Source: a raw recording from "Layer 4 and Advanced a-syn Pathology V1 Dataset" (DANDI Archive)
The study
Alpha-synuclein preformed fibrils, which seed Lewy-like aggregates, were injected into mouse primary visual cortex (V1). Neuronal calcium was then imaged in vivo, in layer 4 at 3-6 months and in another mouse line at an advanced stage.

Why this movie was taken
It is one of many runs collected to follow V1 activity after injection, not chosen for what it shows. It shows live Scnn1a-Cre:GCaMP8s mouse 1269 at 3 months; whether it received fibrils or was a control is not stated. The run is labelled DG, read as drifting gratings; stimulus times are not stored. Two-photon imaging of GCaMP8s, mainly in layer 4 excitatory neurons; it brightens when they fire and does not label aggregates. Left: fluorescence, fixed contrast. Right: same field, dF/F above each pixel's 30th percentile in the clip, 0% (black) to +101% (white); fine speckle is noise and embossed edges are motion. Raw frames 61-660 of 1500 at 10 Hz, 4 averaged per frame (0.4 s), 0-59.6 s of clip time; brief events are blurred. Frames were rigidly aligned and smoothed; bleaching is uncorrected. Scale and depth not recorded; orientation may be rotated or mirrored.

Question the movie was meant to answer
Which cells, if any, change in fluorescence during the visual stimulation run, when, and how are any changes distributed across field and time?

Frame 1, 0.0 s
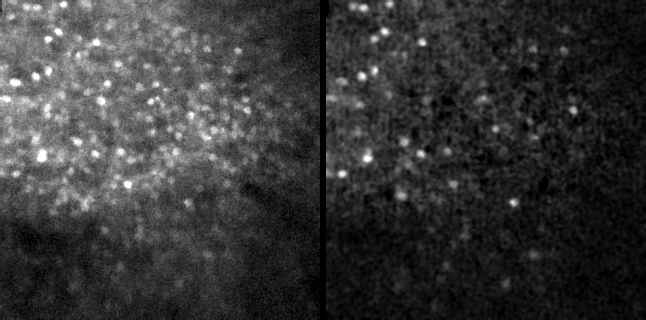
These are mostly layer 4 excitatory neurons of mouse V1, the main cortical target of visual input from the thalamus. When such a cell fires, calcium enters through voltage-gated channels, binds GCaMP8s and brightens the soma; the signal fades as pumps clear the calcium. In mouse V1, drifting gratings generally drive cells tuned to the orientation and direction shown, and neighbours often differ in preference, so responders tend to be scattered. The run probes how this population takes part in visual processing after injection. GCaMP does not reveal aggregates, and this animal's treatment is unknown.

Already a sparse subset is active: roughly twenty somata stand clearly above their own low-fluorescence level, some near the top of the dF/F scale, while most labelled neighbours stay close to baseline. The active cells are concentrated in the densely labelled region, with a few isolated ones beyond it. Some somata with strong raw fluorescence show little dF/F, so their brightness probably reflects high indicator content or persistently raised calcium rather than a transient now. The poorly labelled margin may hold fewer expressing cells, lie at another depth or be poorly illuminated, so its quiet is not evidence of silence. The clip starts mid-recording, so these cells may be grating-driven or spontaneously active.

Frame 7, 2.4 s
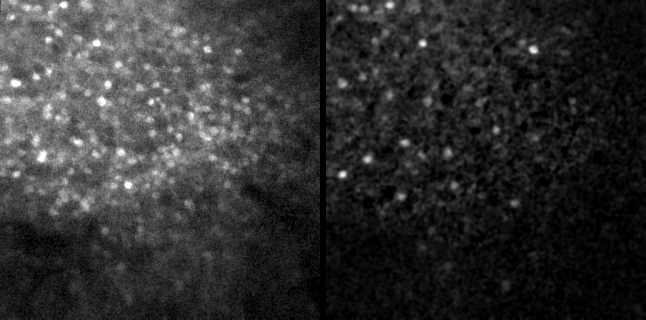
The population is turning over its active cells rather than switching on or off together. Many somata that were bright at the start dim over about 2 s, including a pair in the densely labelled region and the isolated cell just beyond its edge, which holds its signal until about 1.2 s before fading. This staggered decline probably reflects firing that tapers at different times in each cell, followed by calcium clearance, since GCaMP8s signals from brief firing generally fall faster than this.

Against that decline, a few cells are recruited separately. One soma brightens by 0.4–0.8 s and stays partly elevated, another peaks near 1.6 s, and a cell toward the sparsely labelled side starts to rise at 2.0 s and is among the strongest responders by 2.4 s. One cell dims and then rebrightens, suggesting renewed firing. Neighbours of these cells remain near baseline. A change of grating could shift activity between differently tuned cells, but so could spontaneous firing; without stimulus times the two cannot be separated.

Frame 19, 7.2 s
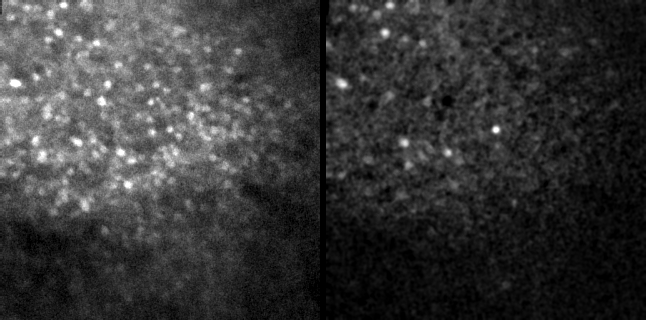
The active set keeps turning over in staggered fashion, and by 7.2 s it has narrowed to about half a dozen strong somata. The responder toward the sparsely labelled side loses most of its signal between 2.4 and 3.2 s, so its firing was probably brief. That makes slow clearance alone a less likely reason for signals that last several seconds elsewhere; renewed or continued firing is likelier, although calcium load and handling differ between cells.

One soma in the densely labelled region peaks around 3.2–4.0 s and then fades to a weak residue, while another near the label's lower edge rises and falls over a similar period. Two widely separated cells strengthen by 4.8 s and remain bright, and another appears only by 7.2 s. One soma stays elevated throughout. With such different time courses and no common onset or local cluster, these cells probably receive different effective drive, but whether from gratings or spontaneous activity remains unresolved.

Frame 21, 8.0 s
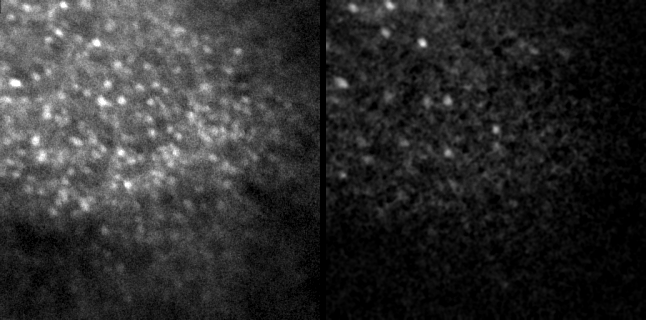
A few cells are now recruited within the same 0.4 s window while others wind down. By 7.6 s, a soma in the upper densely labelled region and two near-neighbours deeper within it brighten. The first is the strongest responder by 8.0 s, whereas the neighbouring pair stops climbing and one of them already fades. Shared input could align these onsets, but three cells at this time resolution could also coincide by chance.

The brighter of the pair was below its 30th-percentile reference at 7.2 s, with its soma barely distinct, then stood out clearly in raw fluorescence. It is therefore probably active often enough to raise its own baseline, so dF/F understates its response.

Meanwhile, a soma in the lower dense region drops to near baseline within 0.8 s, and the strongest cell at 7.2 s dims mainly after 7.6 s. These falls fit reduced firing and calcium clearance. Most neighbours remain quiet.

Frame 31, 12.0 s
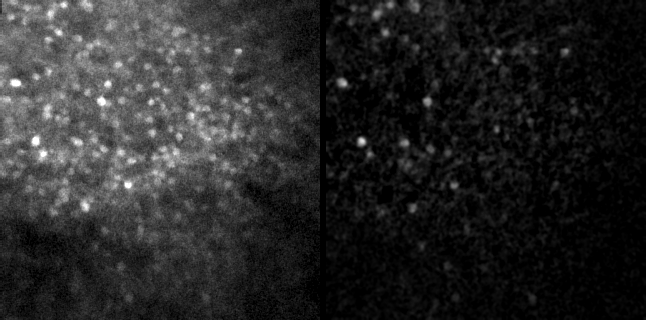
Recruitment continues cell by cell, and firing evidently lasts far longer in some neurons than others. A soma in the densely labelled region is faint at 8.8 s and clear by 9.2 s. It stays near the top of the scale from 9.6 to 11.2 s, then eases but is still the strongest responder at 12.0 s, which suggests nearly three seconds of sustained or repeated firing that has not yet ended.

The near-neighbours that brightened together by 7.6 s now separate: one fades away by 10.8 s, while the other recovers from its dip and peaks near 11.2 s. The strongest cell at 8.0 s is lost a little later, by 11.2–11.6 s. Any input these cells shared at onset therefore did not keep them locked together. A soma near the label's lower edge rises, weakens and peaks again at 10.8–11.2 s, probably from renewed firing.

At 12.0 s the diffuse signal drops by about 4% from 11.2 s, in the poorly labelled margin too, and several faint somata stand out beyond the dense region. The pattern of quiet somata does not change, so a focus shift is unlikely. Weaker excitation, or neuropil quieting, would lower the haze, and the faint cells are probably exposed by it rather than newly firing.

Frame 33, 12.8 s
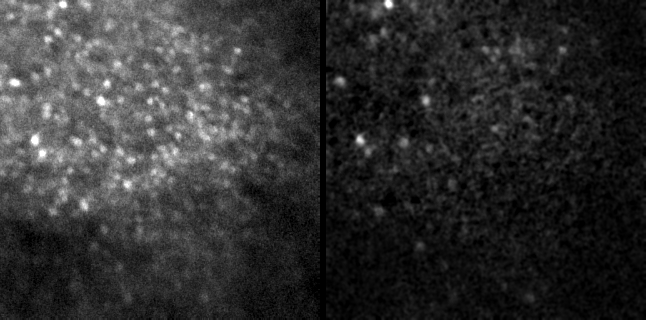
The active set thins further: two somata near the lower edge of the dense label fall to near baseline over about 0.8 s, one of them mostly by 12.4 s, consistent with reduced firing and calcium clearance. At least three somata elsewhere in the dense region, including its strongest, stay elevated, so their firing probably continues or repeats. One soma at the field's edge, already moderately active, brightens sharply between 12.4 and 12.8 s while nearby responders dim. This looks like a new burst in a single cell, though a slight displacement of the tissue by 12.8 s makes its amplitude less certain at the border.

Diffuse signal partly recovers through the upper dense region at 12.8 s, as most of the faint somata beyond it fade again. Renewed neuropil activity could raise the haze, but this reversal, together with the displacement, makes a brief focus shift the likelier source of the changes in those faint cells.

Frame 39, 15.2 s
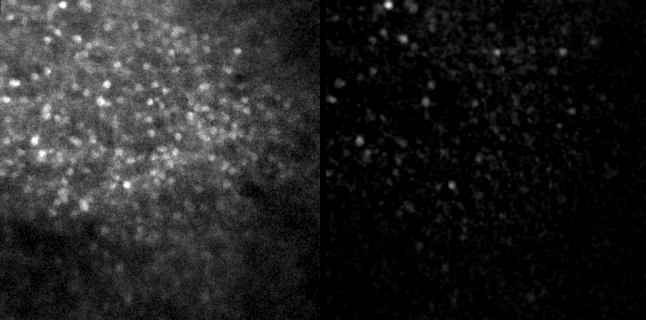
The layer 4 population swaps active cells again, with new recruits starting at different times while the earlier strong responders wind down. The strongest soma inside the dense label fades gradually from 12.8 s but is still visible at 15.2 s, and another long-active soma weakens mainly after 13.6 s, so their firing probably tapers rather than stops abruptly. A near-neighbour of the first brightens at 13.6–14.0 s as that cell declines, so even adjacent cells follow separate courses.

Among the recruits, one soma is clear only at 13.6–14.0 s, probably a short burst. One at the field's edge stays on from 13.6 s, while two in the upper dense region build until about 14.4–14.8 s. The field-edge cell that brightened at 12.8 s remains bright, which supports real, sustained firing.

At 15.2 s diffuse signal drops by about 9%, even across the poorly labelled margin, while the quiet somata keep the same pattern. That argues against a focus shift. Weaker excitation or light collection could do it, but so could broad neuropil quieting, which in layer 2/3 of mouse V1 is coherent over at least 200 µm (PMC5519560). Simultaneous dimming of somata here is weak evidence of reduced firing.

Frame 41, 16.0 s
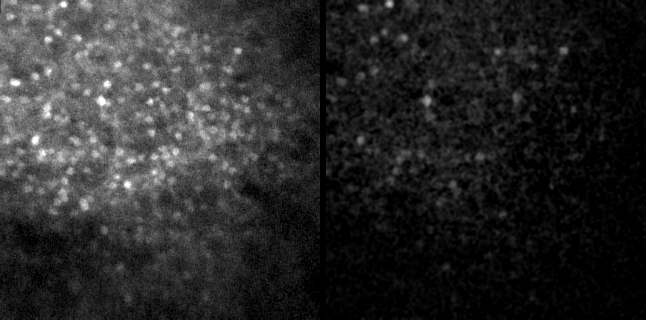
One layer 4 neuron probably fires again: a soma deep in the dense label stays moderately bright through 15.6 s, then becomes one of the strongest responders at 16.0 s. Part of that rise is returning haze, but the soma also gains modestly against its own surroundings, while its adjacent neighbour fades. This opposite change within one pair is hard to explain by a general brightness shift, so the cells probably have separate firing. A soma near the label's lower edge dims mostly by 15.6 s and does not recover, consistent with reduced firing and calcium clearance, while the field-edge responder stays active.

Diffuse signal remains low at 15.6 s, then rises at 16.0 s by about 12% in the dense label and 5–6% in the poorly labelled margin. The whole field therefore brightens, so recovering excitation or light collection probably contributes. The larger rise in the dense label leaves room for a burst of neuropil activity, in axons and dendrites between the somata. The faint somata appearing with the haze are not secure recruits.

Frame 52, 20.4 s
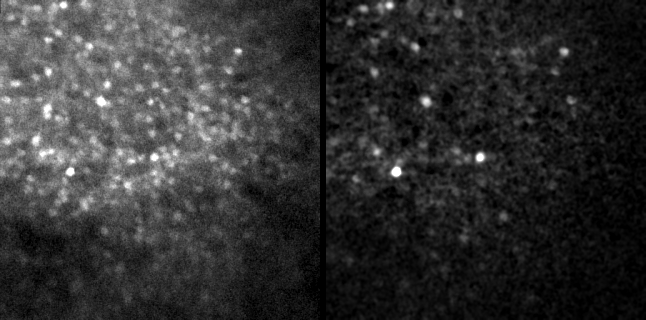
Two layer 4 neurons in the lower dense label build to the strongest responses here, but by different routes. One is clear at 16.8 s, weakens at 17.6 s, then climbs from 18.4 s to near the top of the scale by 19.6–20.4 s, so it probably fires repeatedly and calcium accumulates faster than it is cleared. The other flickers faintly until 19.6 s, then reaches the top of the scale by 20.4 s. It also becomes one of the brightest somata in raw fluorescence, which suggests a strong burst. Diffuse signal changes little, so neither rise needs a brightness or focus shift to explain it.

The deep soma that was strong at 16.0 s dips at 16.8 s, recovers by 17.6 s and stays active, suggesting renewed firing. An upper soma instead peaks only around 17.6 s and is nearly gone by 19.6 s. These mixed durations still show no common onset that would tie them to a grating.

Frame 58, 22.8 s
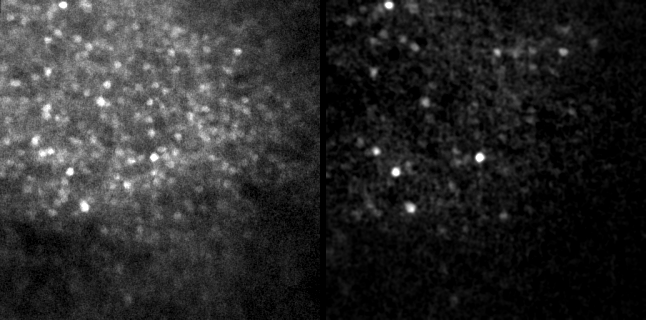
Two lower-layer-label neurons that had just reached the top of the scale keep their calcium high for the whole interval. This sustained signal points to continued or repeated firing rather than one short burst; only the one that rose abruptly by 20.4 s begins to dim, after about 22.0 s, though the clipped scale could hide earlier changes.

A third neuron at the label's lower edge joins late: barely above baseline at 21.6 s, it emerges at 22.0 s and becomes one of the strongest by 22.4–22.8 s. Its ramp over about 0.8 s fits a train of spikes adding calcium faster than it is cleared. Haze falls slightly meanwhile, so a general brightening cannot explain it.

Elsewhere, one soma peaks at about 21.2–22.0 s and then fades, while another declines gradually from 20.8 s. Onsets and offsets remain staggered, so separate effective drive is still likelier than a population-wide response, with grating and spontaneous contributions unresolved.

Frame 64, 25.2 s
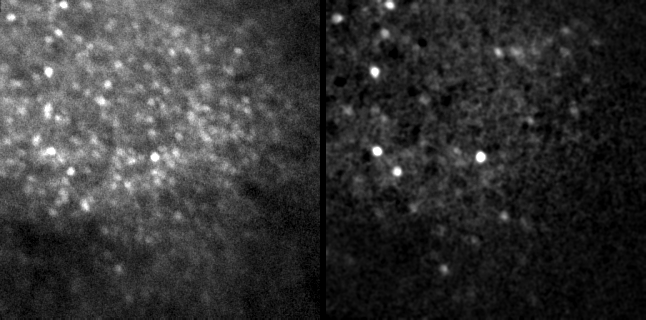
Two layer 4 neurons step up their firing within about the same 0.4 s. One in the upper dense label, which had peaked near 21.6 s and fallen back to about half the scale by 22.8 s, brightens again and sits near the top of the scale from 23.6 s, so this is probably renewed firing. Another at the field's edge, nearly silent until 23.2 s, emerges at 23.6 s and stays bright. Shared input could align them, but two cells may coincide by chance. Both remain active past 1.5 s, so firing probably continues or repeats.

The neuron at the label's lower edge, strong at 22.8 s, fades mostly by 24.0 s, so its burst was brief. Of the two long-active lower cells, one stays near the top of the scale while the other weakens until about 24.4 s and then recovers; its near neighbour, which has been climbing for several seconds, reaches the top by 23.2 s. An isolated soma in the poorly labelled margin becomes clear at 24.4 s, showing that responders exist there too.

At 25.2 s diffuse signal rises, fine detail blurs and some somata fall below baseline. A focus shift or tissue motion explains this better than neuropil activity alone, so small changes then are insecure.

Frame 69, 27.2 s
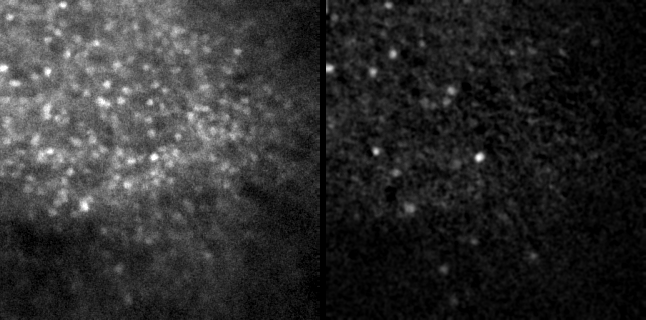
The layer 4 population hands over again: the strong responders at 25.2 s all lose signal, but at different rates, while weaker cells join. The upper neuron recruited at 23.6 s dims mostly after 26.0 s. Of the lower near neighbours, the long-active one fades first, from 25.6 s, while the one that had climbed gradually holds near the top of the scale and falls mainly from 26.8 s. The longest-active cell remains strongest at 27.2 s though it dims late, so its firing probably continues at a lower rate.

Two adjacent somata in the mid dense label rise together to about 26.0–26.4 s and then fade as a neighbour strengthens by 26.8 s, so even this small group is not locked together. An upper soma and one at the field's edge emerge at 26.8 s and are clear by 27.2 s, probably new bursts. Both stand out in raw fluorescence while haze falls, although tissue motion makes the edge cell less secure. The fine pattern of quiet somata also shifts between 24 and 27 s, more than at any haze dip so far, so the focal plane probably moved a little and may exaggerate the shared decline.

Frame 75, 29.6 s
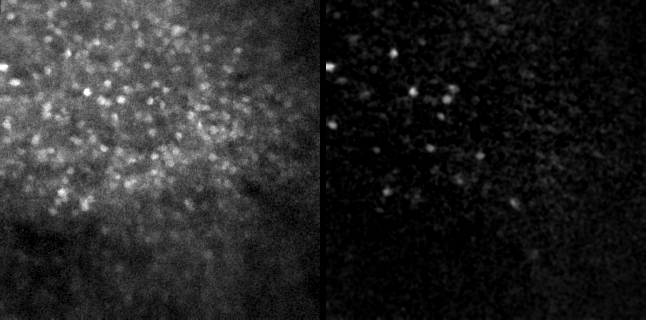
The longest-active neuron in the lower dense label finally winds down as others take over. It holds near the top of the scale through 28.0 s, which supports continued firing after its earlier dip, then declines stepwise to a weak residue by 29.6 s. Such a slow fall fits tapering firing more than an abrupt stop.

Another layer 4 neuron, in the upper dense label, is barely distinct until 28.8 s, then becomes clear by 29.2 s and is among the brightest somata in raw fluorescence at 29.6 s, probably a new burst. One soma lower down instead builds from 27.6 s, peaks at 29.2 s and then fades. Within a small mid-label group, one cell strengthens while its neighbour appears only around 28.4–28.8 s and is lost by 29.6 s, so they still fire separately. The field-edge responder stays active.

Diffuse signal rises at 27.6 s and drops field-wide by 29.6 s. The contrast of quiet somata falls in step with the haze, by about a tenth, while their pattern persists, which favours weaker excitation or light collection over neuropil quieting or a focus shift. The new burst stands out against that drop, whereas the late dimming elsewhere may be exaggerated.

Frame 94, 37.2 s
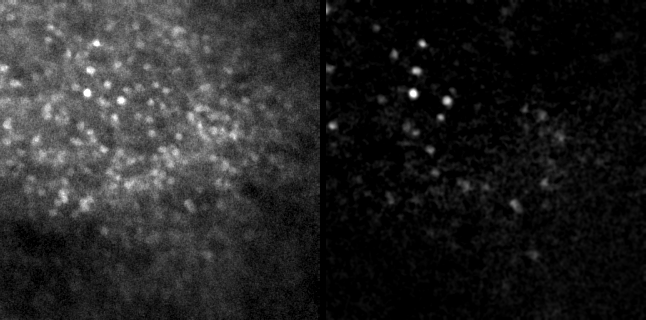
Several layer 4 neurons in the upper dense label now stay active together, the clearest co-active group so far. One, already bright at 29.6 s, strengthens by 30.8 s and stays near the top of the scale through 37.2 s, so its firing probably continues or repeats. Between 32.0 and 33.6 s, two upper somata emerge strongly and two neurons that were already modestly active intensify. Most remain bright through 36.0 s and ease unevenly by 37.2 s.

Diffuse signal falls about 14% to 32.0 s, in the margin too, probably from weaker excitation or light collection or from broad neuropil quieting, and its recovery exaggerates the shared rise. Yet these cells also exceed their 30.8 s levels, and they stand out against their own surroundings and in raw fluorescence, so the recruitment looks real. Quiet somata across the field shift slightly in contrast over the same seconds, so a small plane change may add to it. Common visual input or a spontaneous ensemble could explain the group, which weakens the earlier view of purely separate turnover, although many neighbours stay quiet.

The upper field-edge responder dims only partly by 30.8 s and is weaker by 31.2 s. Deeper in the label one soma gives a strong, short burst around 35.2 s, while weaker somata join from 34.8 s.

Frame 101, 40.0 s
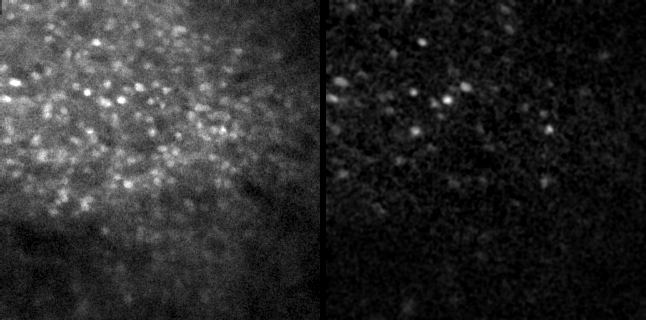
The co-active group in the upper dense label comes apart cell by cell. One member fades to a weak residue by 38.4 s. The brightest holds near the top of the scale until about 39.2 s, then loses much of its signal by 40.0 s. Its near neighbour stays strong throughout, so its firing probably continues or repeats. These separate offsets weaken the case for a tightly bound ensemble: shared drive may have aligned these cells' activity, but it did not hold them together.

Other layer 4 neurons take over at different times. A deeper soma strengthens by 38.0 s, peaks around 38.4 s and persists, dimmer. A cell on the sparsely labelled side of the dense region becomes clear around 39.2 s and brightens by 40.0 s, as does another upper soma from 39.6 s. Both stand out in raw fluorescence, which supports new bursts. Two field-edge somata also brighten, though tissue displacement makes them less secure. A grating change or spontaneous turnover could each explain this handover.

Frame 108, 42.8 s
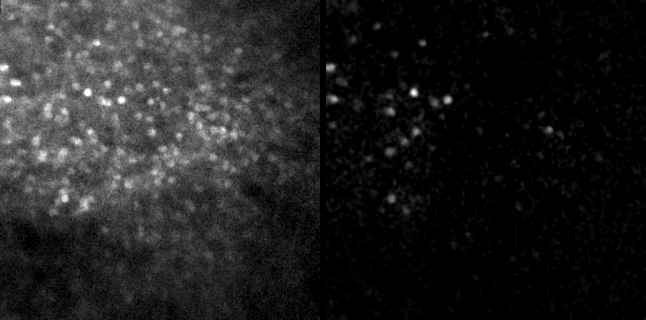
Layer 4 neurons again follow separate firing patterns, from brief bursts to repeated activity. In the mid dense label, one soma jumps up by 40.8 s, weakens by 41.6 s and is nearly lost by 42.0 s, fitting a short burst. Another brightens by 40.8 s, dips through 42.0 s and becomes the strongest by 42.4–42.8 s, so it probably fires again; its rebound occurs while haze stays low.

The strongest neuron at 40.0 s holds its signal until about 41.6 s, then declines. Its immediate neighbour builds to 41.6 s and fades, whereas a second nearby cell is mostly lost by 40.8 s. Proximity therefore does not impose a shared time course. A field-edge soma rises sharply at 40.8 s and remains active, though less strongly.

The responder toward the sparsely labelled side loses about a third of its signal by 40.8 s but stays distinct through 42.8 s, so its firing probably continues at a lower rate. Diffuse signal falls across the field by 41.6 s, probably from weaker excitation or broad neuropil quieting, and may exaggerate later dimming. A weak lower-edge recruit strengthens despite it.

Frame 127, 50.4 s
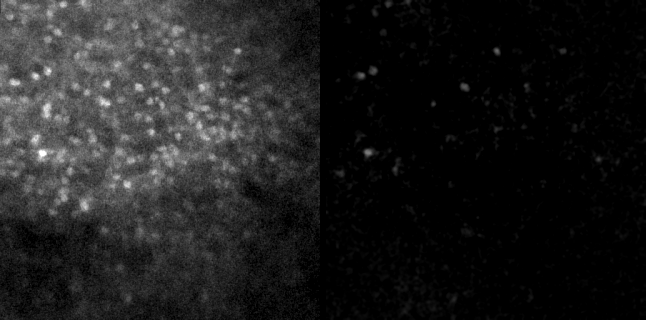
Layer 4 activity passes from the mid-label group to a smaller, scattered set of neurons. The strongest soma at 42.8 s dims through 45.2 s, is a weak residue by 46.4 s and is gone by 49.2 s, consistent with tapering firing and calcium clearance. Its two near neighbours stay clear through 45.2 s, then fade. A field-wide fall in signal at 43.2–44.0 s, with the soma pattern unchanged and so probably not a focus shift, exaggerates the first losses, but several deeper responders do not return as haze recovers.

Recruits start at different times. A deep soma is bright by 45.2 s and peaks around 46.4 s; as it fades, its touching neighbour lights up from about 48.4 s and has replaced it by 49.6 s, so what looks like one long-lasting spot is two neurons in succession. An upper soma peaks around 46.4 s, weakens, then partly recovers. Two more emerge by 48.0 s; as one dims at 50.4 s, its adjacent neighbour becomes clear, again arguing for separate firing. A field-edge soma loses its dF/F yet stays bright in raw fluorescence, so its baseline is probably high. The handover could be grating-driven or spontaneous.

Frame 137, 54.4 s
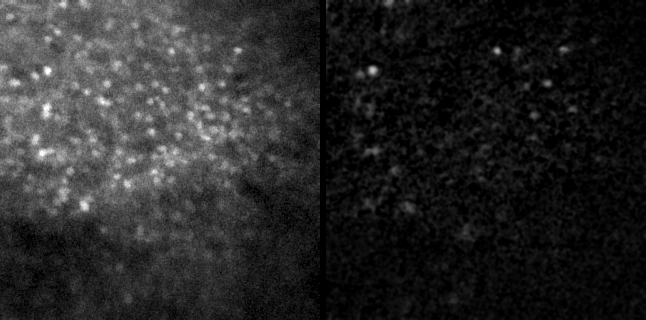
Two layer 4 neurons in the upper dense label fire more strongly, but on different schedules. One, already active, strengthens by 51.2 s, stays strong through 53.6 s and eases by 54.4 s. The other stays weak until 51.6 s, then climbs to a strong peak by 52.8 s and persists, while its immediate neighbour fades. Continued or repeated spiking probably sustains both.

Elsewhere, a mid-label soma is clear only around 51.6 s, fitting a short burst, and another fades steadily from 50.4 s. The deep soma that took over from its touching neighbour peaks at 52.4 s and declines as a second adjacent cell emerges by 53.6 s.

Several somata toward the sparsely labelled side brighten together around 52.4–52.8 s, and another follows at 53.6 s. They rise well above the haze around them while the pattern of quiet somata stays the same, so brief shared drive to a local group is likelier than a focus shift; most have weakened by 54.4 s. Haze then spreads across the field, through neuropil activity or stronger excitation. A lower-edge soma appears at 54.4 s and is also distinct in raw fluorescence, so it is probably a new burst.

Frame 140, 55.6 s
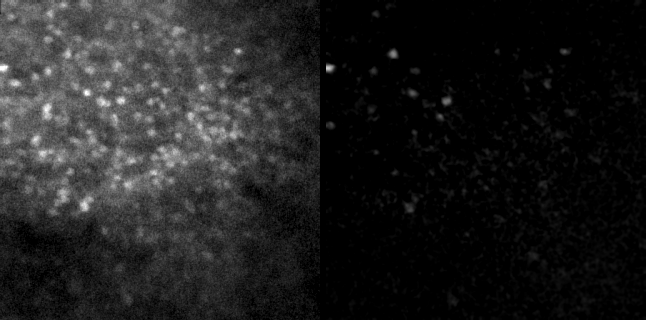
Layer 4 activity is handed over within about a second. The two upper neurons that were strongest lose signal from 54.8 s and are weak or nearly gone by 55.6 s, probably because firing tapers and calcium is cleared. They dim before the haze falls through the upper dense label at 55.6 s, and also against their own surroundings, so that fall, although it may exaggerate the loss, need not cause it.

The recruits are not new cells. An upper soma is faint at 54.8 s and climbs through 55.6 s, and a mid-label soma emerges at 55.2 s; two near neighbours appear only at 55.6 s, the brighter also standing out in raw fluorescence. All four belonged to the upper-dense group that was active together around 33–36 s, and most of its members had been quiet since the mid-40s. This points to drive that the group shares, from a repeated stimulus or a spontaneous ensemble, although the onsets are staggered. A field-edge soma brightens from 54.8 s, though tissue displacement makes its amplitude insecure.

The lower-edge soma strengthens at 54.8 s and then fades by 55.6 s, so its burst was brief. Grating and spontaneous drive remain unresolved.

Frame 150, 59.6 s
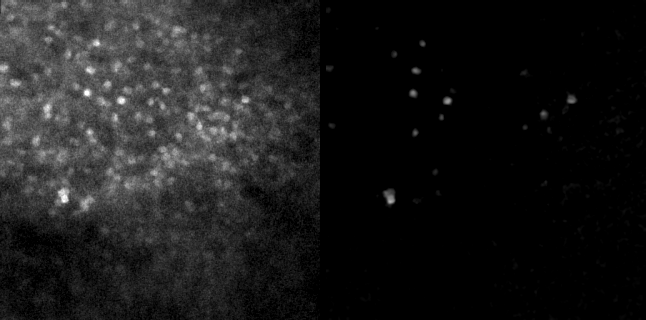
The upper-dense layer 4 group comes back as a whole. The brighter of the two near neighbours that appeared at 55.6 s strengthens by 56.0 s, holds through a field-wide fall in haze at 56.8 s, dims by 58.8 s and partly rebrightens by 59.6 s, so it probably fires repeatedly. Its partner looks weak but stays about 30–50% above its own surroundings, and other upper and mid-label members join between about 57.2 and 58.4 s. Of the nine cells most active here, eight were also among the most active at 33–36 s, far more overlap than independent firing would give. Quiet somata shift slightly in contrast the same way, so a small focus change may add to it, but the strong cells are clear in raw fluorescence and rise at their own times.

At the label's lower edge, one soma emerges at 57.6 s and is strong by 58.0 s; its touching neighbour follows from 58.8 s and is the brighter by 59.6 s. Local shared input or chance could explain this sequence. Two somata toward the sparsely labelled side are clear by 59.6 s, probably new bursts.

Across the minute, activity stays sparse, with staggered onsets inside a slower exchange between groups; without stimulus times, none can be assigned to gratings.

